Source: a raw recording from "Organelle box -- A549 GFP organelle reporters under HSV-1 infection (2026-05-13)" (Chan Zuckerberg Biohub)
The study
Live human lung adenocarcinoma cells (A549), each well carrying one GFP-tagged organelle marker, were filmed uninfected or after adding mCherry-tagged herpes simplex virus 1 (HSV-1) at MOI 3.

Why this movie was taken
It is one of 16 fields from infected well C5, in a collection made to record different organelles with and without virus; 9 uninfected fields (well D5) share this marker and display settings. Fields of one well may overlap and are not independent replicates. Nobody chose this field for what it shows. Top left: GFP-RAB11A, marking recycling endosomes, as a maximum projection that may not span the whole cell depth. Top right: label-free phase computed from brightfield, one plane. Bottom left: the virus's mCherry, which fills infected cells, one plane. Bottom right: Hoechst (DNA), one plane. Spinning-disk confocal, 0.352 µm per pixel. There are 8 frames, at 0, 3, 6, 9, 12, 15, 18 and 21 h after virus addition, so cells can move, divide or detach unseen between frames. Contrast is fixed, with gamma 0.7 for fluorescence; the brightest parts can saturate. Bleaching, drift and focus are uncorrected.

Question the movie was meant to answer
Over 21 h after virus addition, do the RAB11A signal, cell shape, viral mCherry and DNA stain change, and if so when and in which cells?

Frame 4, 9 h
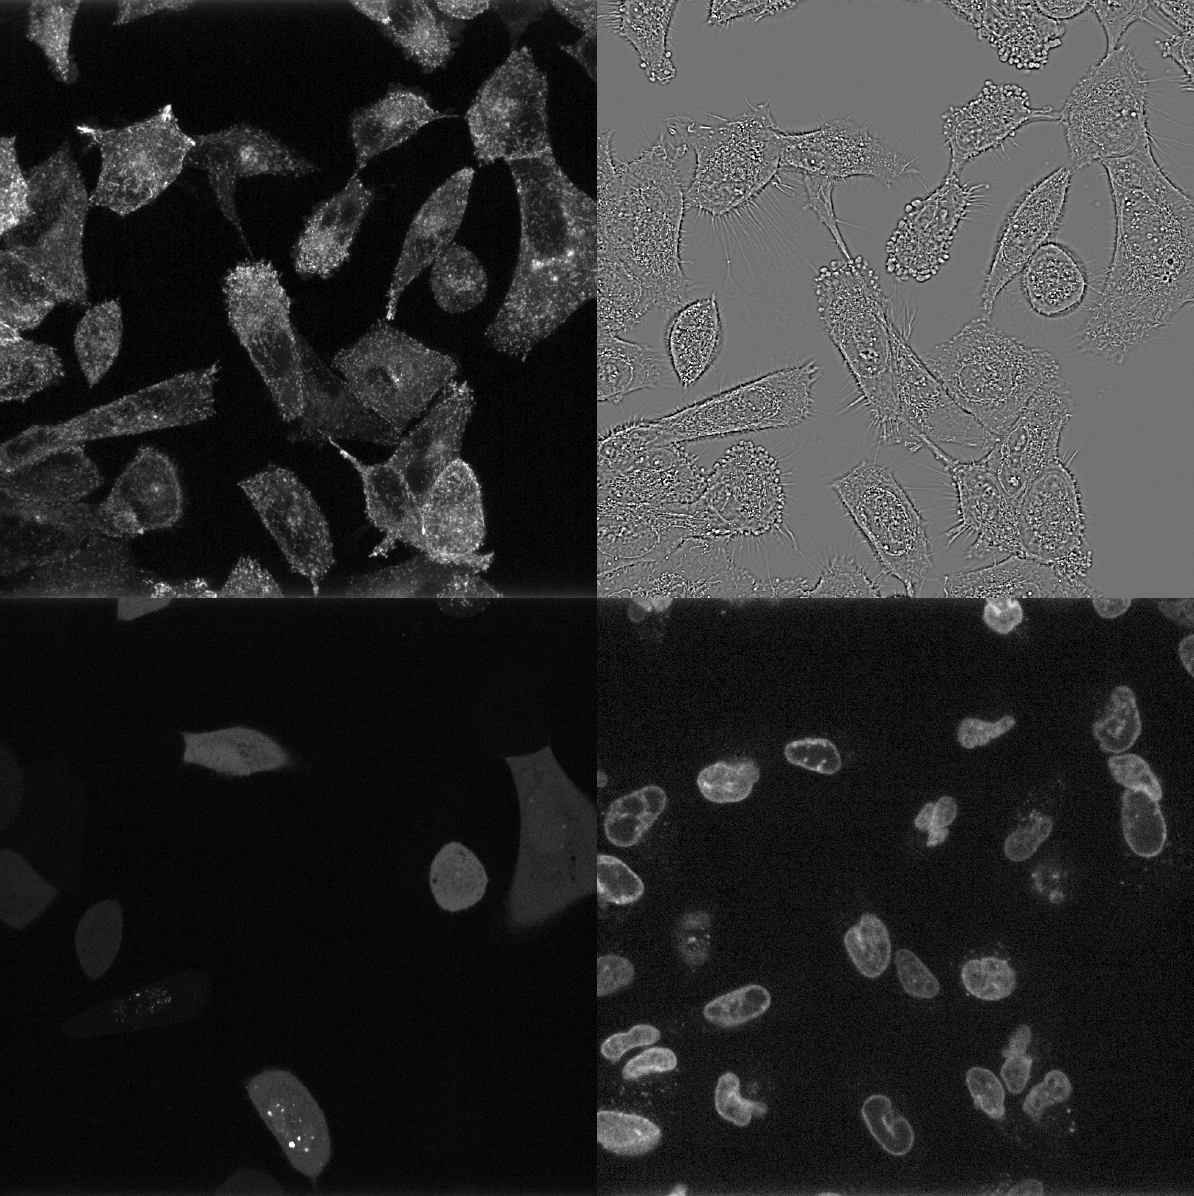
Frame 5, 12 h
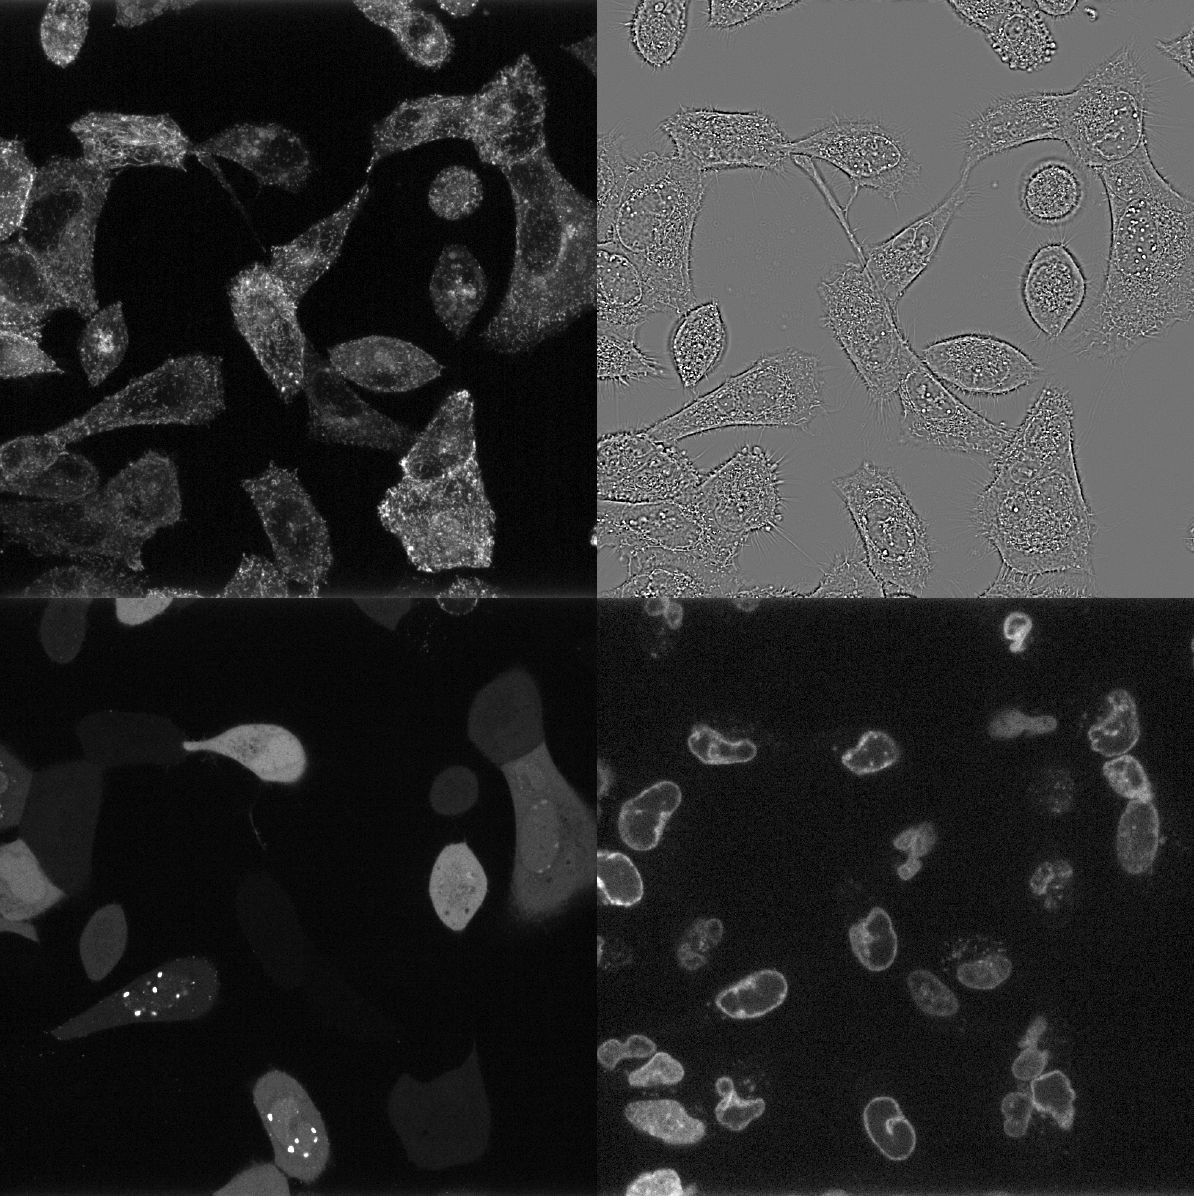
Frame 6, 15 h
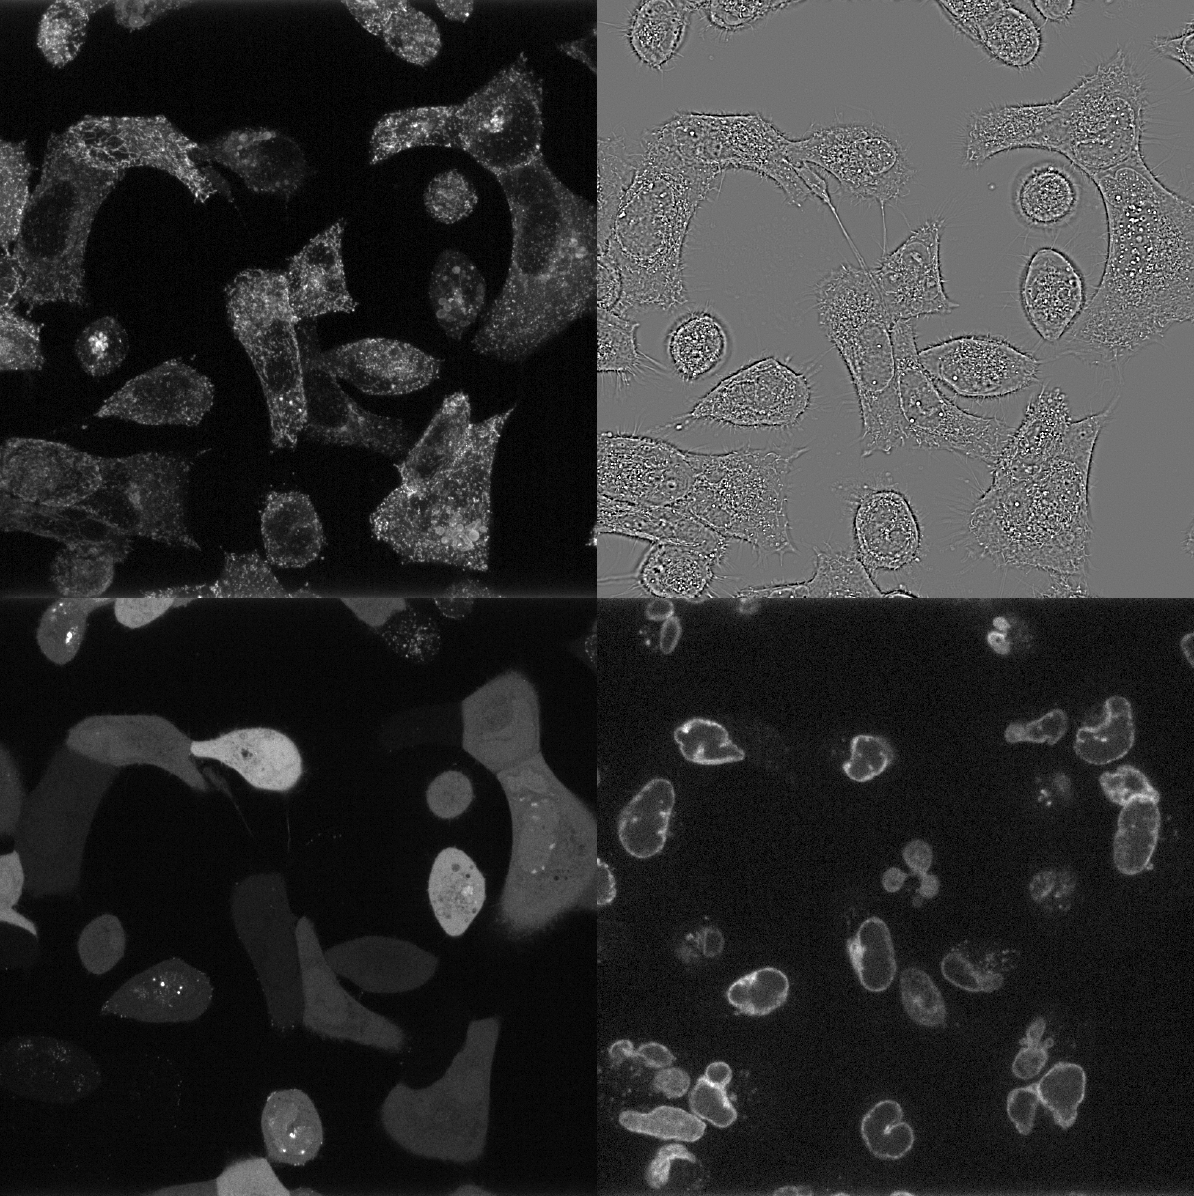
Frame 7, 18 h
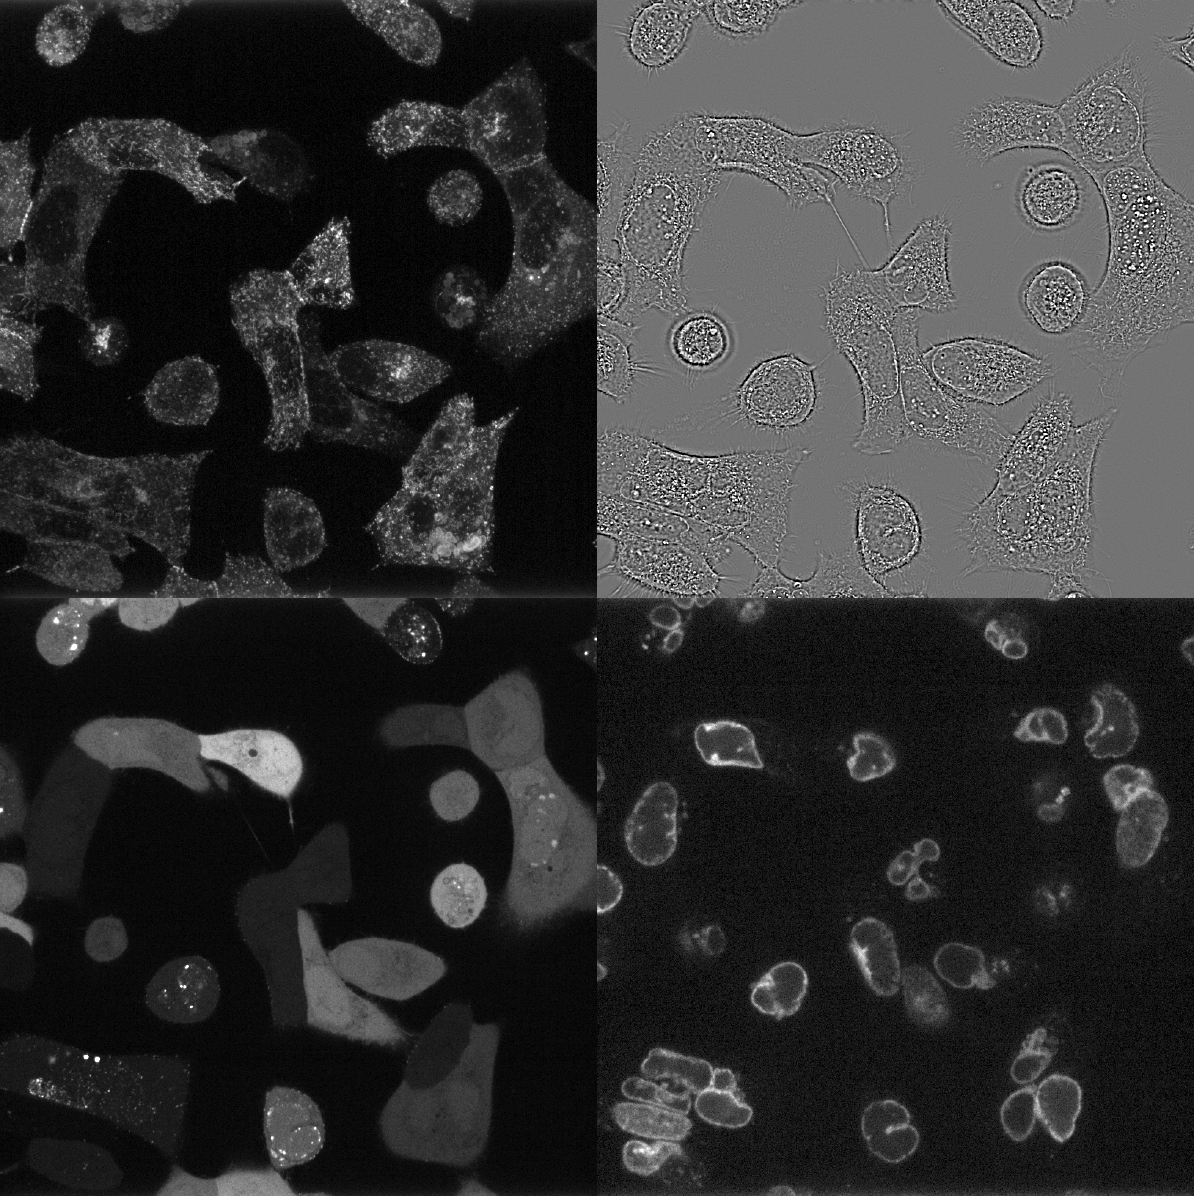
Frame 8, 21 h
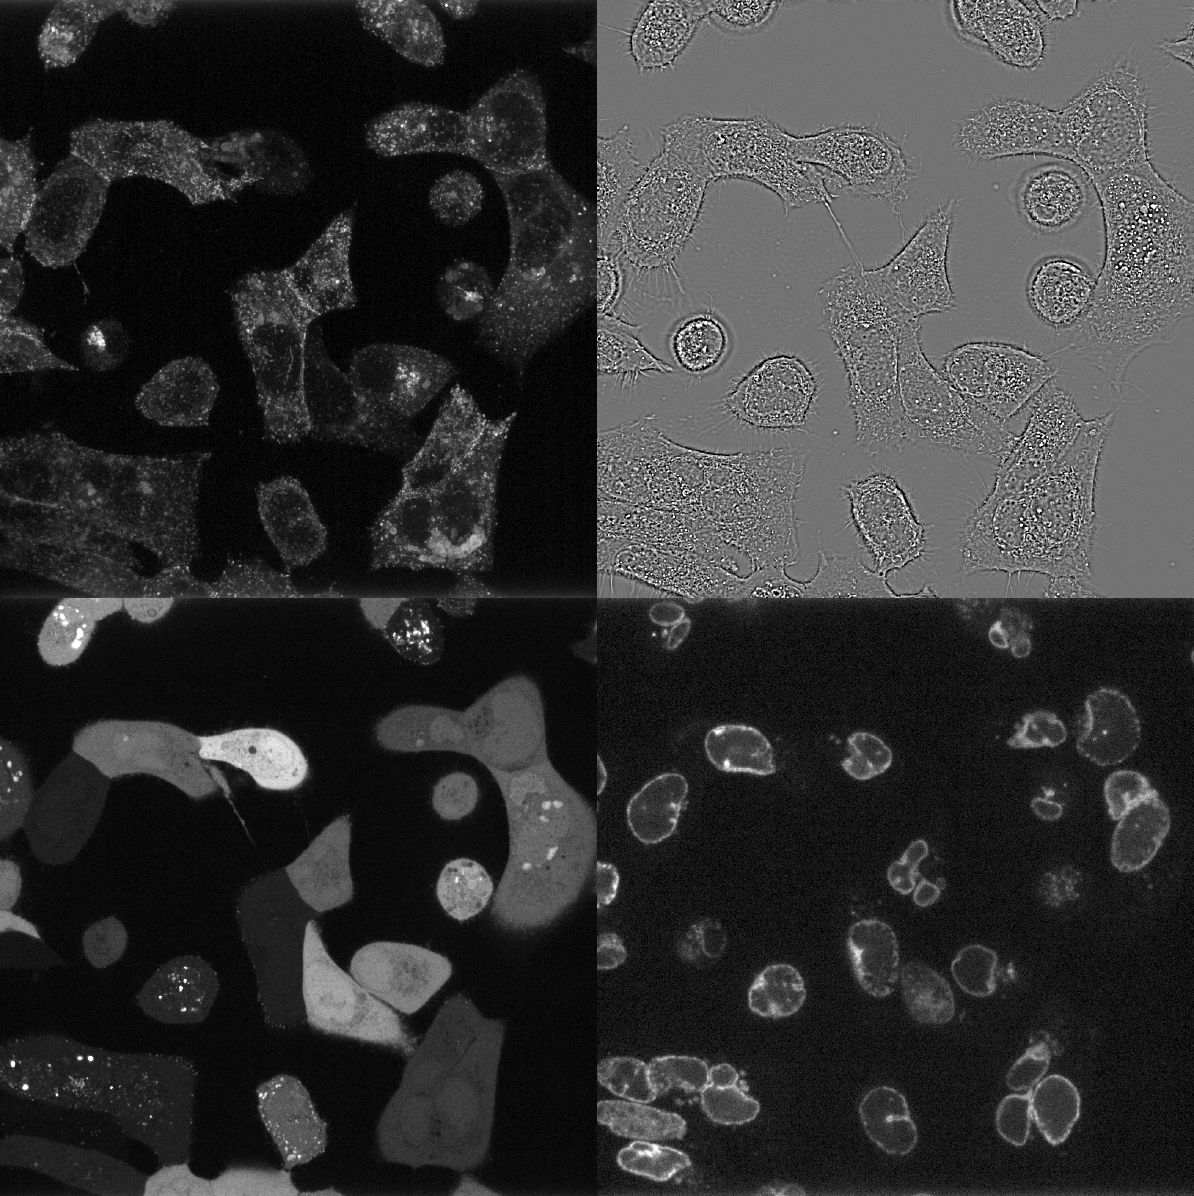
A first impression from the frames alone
A subset of infected cells builds large, rounded RAB11A-positive compartments, not ordered by viral reporter level. Seen: discrete puncta give way to rounded compartments, some 3-4 µm across. They appear at 9-12 h in two of the brightest mCherry cells and only at 15 h in the lower-right cell of moderate mCherry, where they persist and tighten into a curved perinuclear band by 21 h. Many infected cells keep ordinary puncta, and the uninfected fields compared showed only one small cluster of rounded vesicles. Known: HSV-1 envelopment uses recycling endocytic membrane (PMC8262985). Inference: recycling endosomes fuse or fail to shed tubules, or RAB11A is recruited to another swollen compartment such as macropinosomes, late endosomes or an assembly site. The lower-right swelling follows probable fusion, so merging of two endosome pools is another possible trigger.

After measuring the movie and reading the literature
Some herpes-infected cells grow rounded RAB11A-marked compartments
In three fields of herpes-infected lung cells, 12 of 60 image crops showed a recycling-vesicle marker on rounded compartments several micrometres wide, against 0 of 60 crops from three uninfected fields; only one of these was shown to be a true vacuole, and the cause is untested.

What is missing comes first. No test here identifies the organelle or shows that virus replication is the cause: there is one infected and one uninfected well, no cargo marker and no z-stack. Only one vacuole was proved by other channels. The claim that the event is not ordered by viral reporter is unproven.

RAB11A normally marks small recycling vesicles. In the three uninfected fields opened it remains fine puncta, often with haze beside the nucleus. In the main movie all three named infected cells also show smooth discs: the crescent from 9 h, the right-hand spindle from 12 h, and the lower-right two-nucleus cell at 15 h, where they form a curved band by 21 h. One disc in each of two cells measured 3.2-4.6 µm, the largest possibly two discs; the spindle is by eye only.

In field C_5_4 one cell carries a chain of discs by 6 h, with mCherry still at background but its chromatin rim visible. The largest reaches 6 µm, is a ring in phase, and is a hole in mCherry (0.74 and 0.76 of surroundings, but 0.95 at 18 h). Maximum projection could stack small vesicles into an apparent disc; it cannot create the single-plane ring and hole. Main-movie discs did not pass that test (0.89, 1.02, 1.37), so projection stacking stays open for them.

In shuffled crops at 21 h, discs appeared in 12 of 60 infected (about 10 distinct cells at most) and 0 of 60 uninfected; 20 further infected crops held compact clumps, which are probably clustered vesicles. Blinding was partial. A coarse detector rises in every infected field and not in controls at a strict threshold, but does not separate them at a lenient one, and dimmer cytoplasm may inflate it. The first reader also mentions one rounded cluster in an uninfected field that I could not check.

On timing, the three named cells actually develop discs in the brighter reporter cells first. The C_5_4 cell points the other way, and at 21 h disc-bearing crops did not differ in mCherry (p=0.96, n=12 vs 48, not onset-aligned). This leaves the question open.

No paper accompanies the data. The nearest result is PMC12346171: Rab11 accumulates in HSV-1-infected cells, with larger Rab11/gD vesicles described under drug treatment. Early endosomes gathering and partly merging is known; one tomography study found smaller vesicles. What remains new is micrometre RAB11A compartments in untreated living cells, one a proven vacuole: a modest new case of known endosomal remodelling.

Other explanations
1) Max projection stacking small vesicles from different depths: excluded for the one C_5_4 vacuole, since phase and mCherry are independent single planes; less likely for smooth rimmed discs in the spread lower-right cell; open for the rounded spindle and most scored crops. It is the likely reading of the separate compact clumps (20/60). About 20% for discs in general.
2) Generic stress vacuolation or macropinosomes recruiting RAB11A in retracting cells: not excluded, and compatible with the best explanation. For: one well, cells shrink. Against: the lower-right cell stays spread. About 35-40% as mechanism.
3) GFP-RAB11A overexpression: not sufficient alone, as bright uninfected cells lack discs; may sensitise.
4) Cell fusion pooling endosomes: possible in the lower-right cell; not required in the crescent cell, which shows one lobed nucleus. Untested overall.
5) Saturation or mCherry bleed-through: unlikely (about 3%); saturation is tiny and the clearest discs are present when mCherry is at background.
6) Sparser, dimmer infected cells making objects easier to see: partly affects the detector and my scoring; does not explain the phase-confirmed vacuole.

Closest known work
NEAREST: PMC12346171 (opened). Same: Rab11 immunostaining accumulates in HSV-1-infected RPE-1 cells at 24 h relative to uninfected. Differs: larger intracellular vesicles containing gD with Rab11 are described for procaine-treated infected cells, fixed, no time course. Left as new: micrometre RAB11A discs in untreated infected living cells, one shown as a vacuole.
PMC7948757 (opened): HSV-1 single-cell organelle timing; Rab4a/EEA1 early endosomes gather beside the nucleus, partly merge with gC-rich compartments, then disperse. Rab11 not in passages read; vesicles small.
PMC8262985 (opened): HSV-1 uses recycling endocytic membrane; CHMP4C depletion gives accumulation and tubulation, not rounded swelling.
PMC4345966 (opened): Rab11 depletion cuts HSV-1 yield 12.5-fold; no swelling in passages found.
PMC9262197 (opened): juxtanuclear vesicles increase but mean width falls in HSV-1-infected U2OS cells, the opposite size trend.
PMC9124743 (opened): a coronavirus, M protein with Rab11 in vesicular and vacuolar structures.
PMC11496782 (opened): label-free imaging of JEV infection, not HSV-1.
PMC11581322, PMC4355371 (search openings only): virus-induced vacuolation as a general phenomenon. Passages were read by keyword; figures were not inspected.

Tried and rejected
A check failed on grayscale loading; a check returned no output and was replaced by a check. LoG blob diameters did not discriminate: they 'found' 4-6 µm blobs at 3 h, before any disc was visible, and their median mCherry in/out was about 1 throughout; discarded. The morphological detector separates wells at threshold 1.0 but not in absolute counts at 0.45, and its top hits include borders and dense puncta. Two spindle measurement points missed the discs. Systematic mCherry exclusion was not shown outside one vacuole. Onset relative to chromatin rim or mCherry was not measured across cells.

